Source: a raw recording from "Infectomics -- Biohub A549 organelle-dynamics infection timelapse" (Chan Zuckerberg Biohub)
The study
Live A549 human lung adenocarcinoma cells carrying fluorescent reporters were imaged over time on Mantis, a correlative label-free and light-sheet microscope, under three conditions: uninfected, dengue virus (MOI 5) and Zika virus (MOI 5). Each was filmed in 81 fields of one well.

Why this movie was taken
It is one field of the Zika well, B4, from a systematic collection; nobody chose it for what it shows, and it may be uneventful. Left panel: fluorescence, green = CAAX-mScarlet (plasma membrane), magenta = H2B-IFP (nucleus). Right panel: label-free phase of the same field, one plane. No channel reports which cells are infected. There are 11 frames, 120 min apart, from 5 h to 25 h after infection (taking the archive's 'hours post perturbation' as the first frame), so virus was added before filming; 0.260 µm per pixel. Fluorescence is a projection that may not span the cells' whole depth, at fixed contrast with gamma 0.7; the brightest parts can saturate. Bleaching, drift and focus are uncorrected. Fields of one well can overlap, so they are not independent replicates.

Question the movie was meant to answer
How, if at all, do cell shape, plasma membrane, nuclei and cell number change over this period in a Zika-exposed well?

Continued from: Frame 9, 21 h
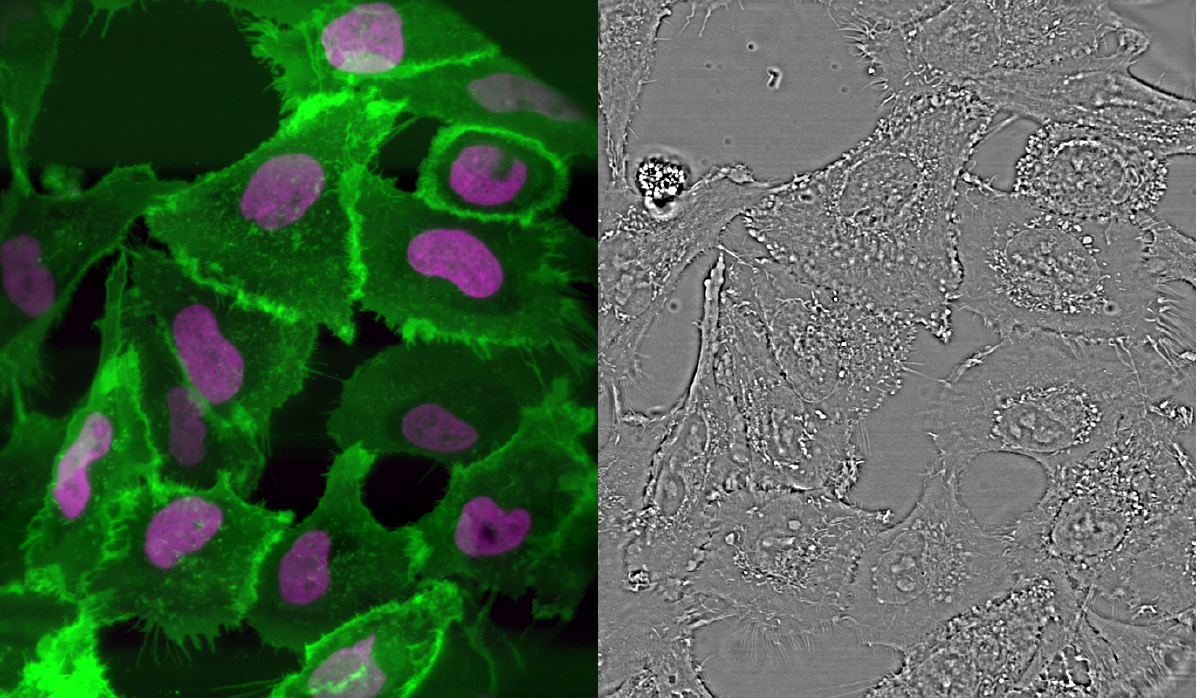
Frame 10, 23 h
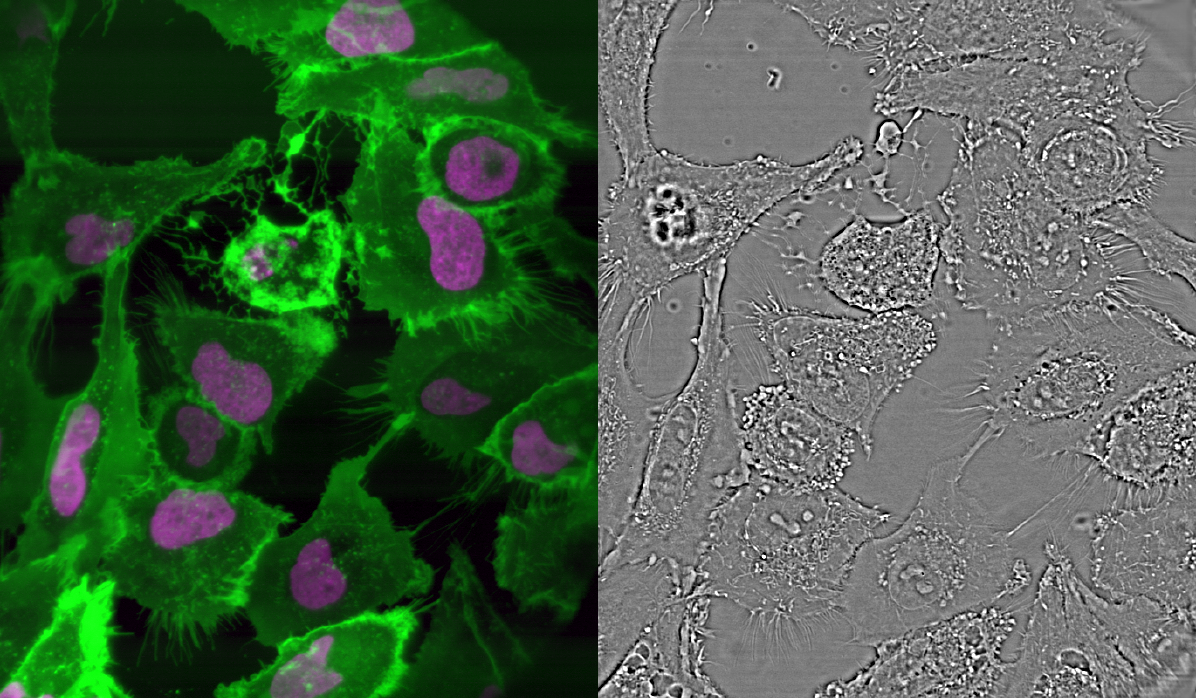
The largest cell has collapsed and is probably dying, the clearest such event so far. Well spread with an intact oval nucleus at 21 h, it has shrunk to a dense, granular body, and its H2B is reduced to patchy remnants holding about a fifth of its earlier signal. CAAX membrane is crowded around dark spaces that may be vacuoles, and a branched, beaded web of retraction fibres marks its former footprint, so the body contracted faster than its adhesions released. Mitotic rounding also leaves fibres, but should concentrate chromatin brightly. Apoptosis or another lytic or vacuolating death fits. In other work Zika can kill cells by apoptosis or by a vacuolating, paraptosis-like route (PMC6971992), but it cannot be assigned here.

Vacuolation is also spreading. A cell entering at the lower left, still attached and ruffled, now contains large clear vacuoles. The right-hand cell with the cleft nucleus has contracted, turned granular and left long retraction fibres, but its chromatin is unbroken.

The other neighbours remain attached with intact nuclei. The cell below the collapsed one has narrowed, leaving parallel fibres, and the migrating daughter beside it has compacted with a granular margin, without nuclear breakup. The cell from the left now overlaps the older detached body, perhaps engulfing it, though it may merely lie on top.

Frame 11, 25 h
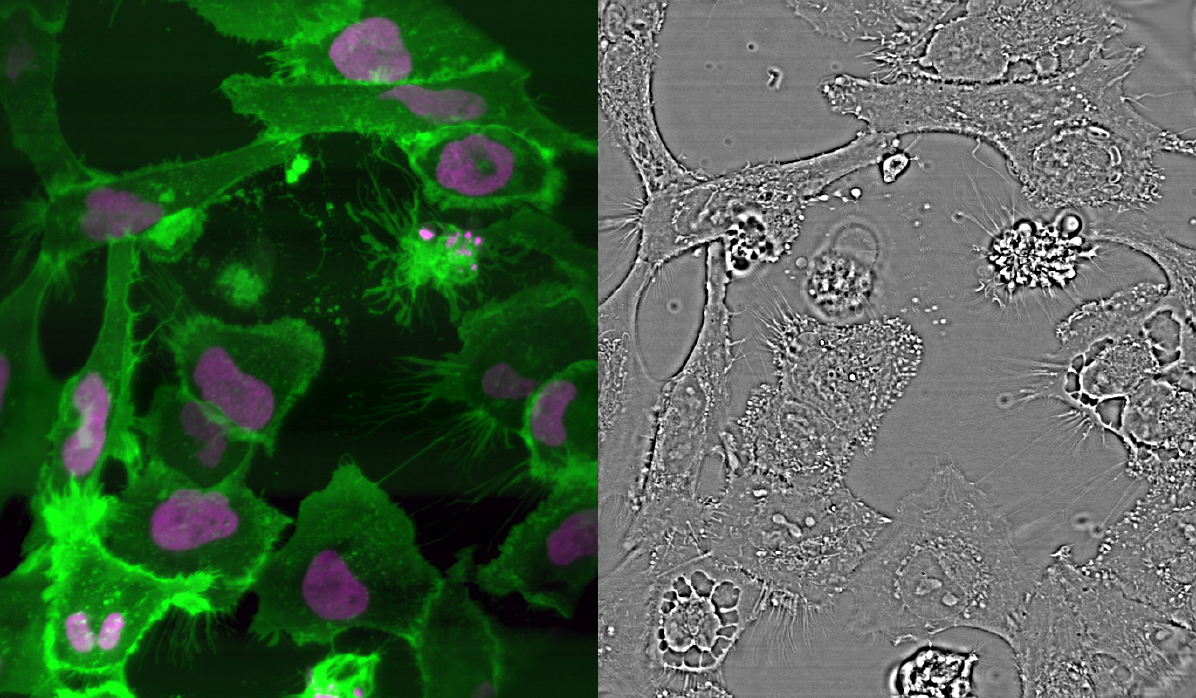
Death has spread to the largest cell's right-hand neighbour, the clearest apoptosis so far. Spread with an intact nucleus at 23 h, it is now a blebbed, refractile knot with H2B in bright fragments, as expected when caspases dismantle cortex and chromatin; retraction fibres fringe it. The largest cell's remnant has lost visible H2B and most CAAX, leaving a granular ghost with a pale bleb, so it has probably lysed. The lower-edge cell that blebbed at 19 h and then respread has contracted into a refractile, CAAX-rich mass with clumped H2B, so its recovery did not last and it may be dying.

Vacuolation has become far more extensive. Vacuoles about 3–6 µm across completely ring the nuclear region of the lower-left cell, which held fewer at 23 h. They have newly formed in the right-hand cell and in the adjoining non-migrating daughter, which has shrunk and left a fan of retraction fibres, and smaller ones lie beside the top cell's nucleus. The lower-left cell holds two small H2B bodies inside one vacuole ring, so a lobed nucleus or binucleate cell is likelier than two separated daughters. In other work, Zika drives ER-derived vacuolation and paraptosis-like death (PMC6971992). Three uninfected fields imaged the same way show no such rings or blebbed bodies now, so light exposure alone is a less likely cause, but vacuole origin and infection remain unproven.

Other cells remain spread. The compacted migrating daughter has flattened again, so its stress was reversible. The older detached body has shifted along the left-hand cell, leaving engulfment unproven.

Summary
A549 cells crawl by protruding ruffled lamellae, gripping the substrate and retracting their rear, so contacts in this loose patch kept forming and breaking. From 5 to 15 h this dominated: membrane-rich seams appeared and parted, leaving retraction fibres, and nuclei deformed as cells squeezed past one another. One cell probably divided between 5 and 7 h: two small cells replaced it, respread by 9–11 h, and each carried roughly half its H2B. Blebbing reversed in one cell (11 to 13 h), but a lower-edge cell that blebbed at 19 h and respread had contracted into a refractile mass by 25 h.

Later, damage appeared in some cells. A weakly labelled cell probably detached and died by 17 h. Large clear vacuoles were visible in an edge cell from 21 h and in another by 23 h, and by 25 h they ringed or bordered nuclei in several still-attached cells. The largest cell, well spread at 21 h, collapsed by 23 h and was a ghost without visible H2B at 25 h. Its right-hand neighbour had blebbed and fragmented its chromatin by 25 h, as in apoptosis. Many neighbours stayed spread and apparently healthy.

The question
The movie answers partly. Shape changed throughout, mainly by ordinary migration, with vacuolation added from 21 h and collapse and death at 23–25 h. Membrane ruffles, seams and CAAX puncta fluctuated without a lasting trend. Most nuclei stayed intact, while H2B fragmentation or loss was confined to dying cells. Overall H2B signal roughly halved here and in uninfected wells, so that fading is probably bleaching. Cell number did not clearly fall: eleven nuclei at 5 h, about nineteen including edge fragments at 17 h and fourteen or fifteen intact at 25 h, but cells crossed the field edges, so this measures neither growth nor survival. Three uninfected fields stayed spread and filled their gaps, with no blebbed bodies or vacuole rings at 23–25 h, whereas two other fields of this Zika well contained blebbed, refractile bodies. In other Zika-infected A549 cultures rounding begins around 24 h (PMC9431523). The late damage is therefore compatible with Zika, but without an infection marker, and with one well per condition, cause is not established.

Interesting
1. Large phase-clear vacuoles appear from 21 h and by 25 h ring nuclei in cells that remain attached. They could be swollen ER, as reported for Zika-induced paraptosis-like death (PMC6971992), or macropinosomes or swollen endosomes. Their presence is fairly certain, their origin is not. Test with ER and endosomal markers, dextran uptake and viral envelope or NS staining, against replicate uninfected wells.

2. Two cells sharing a seam at 21 h collapsed one after the other, with different endings: H2B loss without obvious bright fragments, then fragmentation. This could mean distinct death routes, local viral spread or chance; confidence in the contrast is moderate, given two-hour gaps. Test with faster imaging, caspase-3/7 and membrane-permeability dyes, and neighbour statistics across fields.

3. The compact upper-right cell's nucleus was dented at 19–21 h and had an H2B-poor hollow at 23–25 h. Persistence over four frames favours a real indentation, perhaps by perinuclear organelles, over sampling alone. An uninfected nucleus was notched at 17–19 h and round at 21 h, so a notch is not specific to Zika; confidence in any viral link is low. Test with full-depth stacks plus lamin, nucleolar and dsRNA staining.

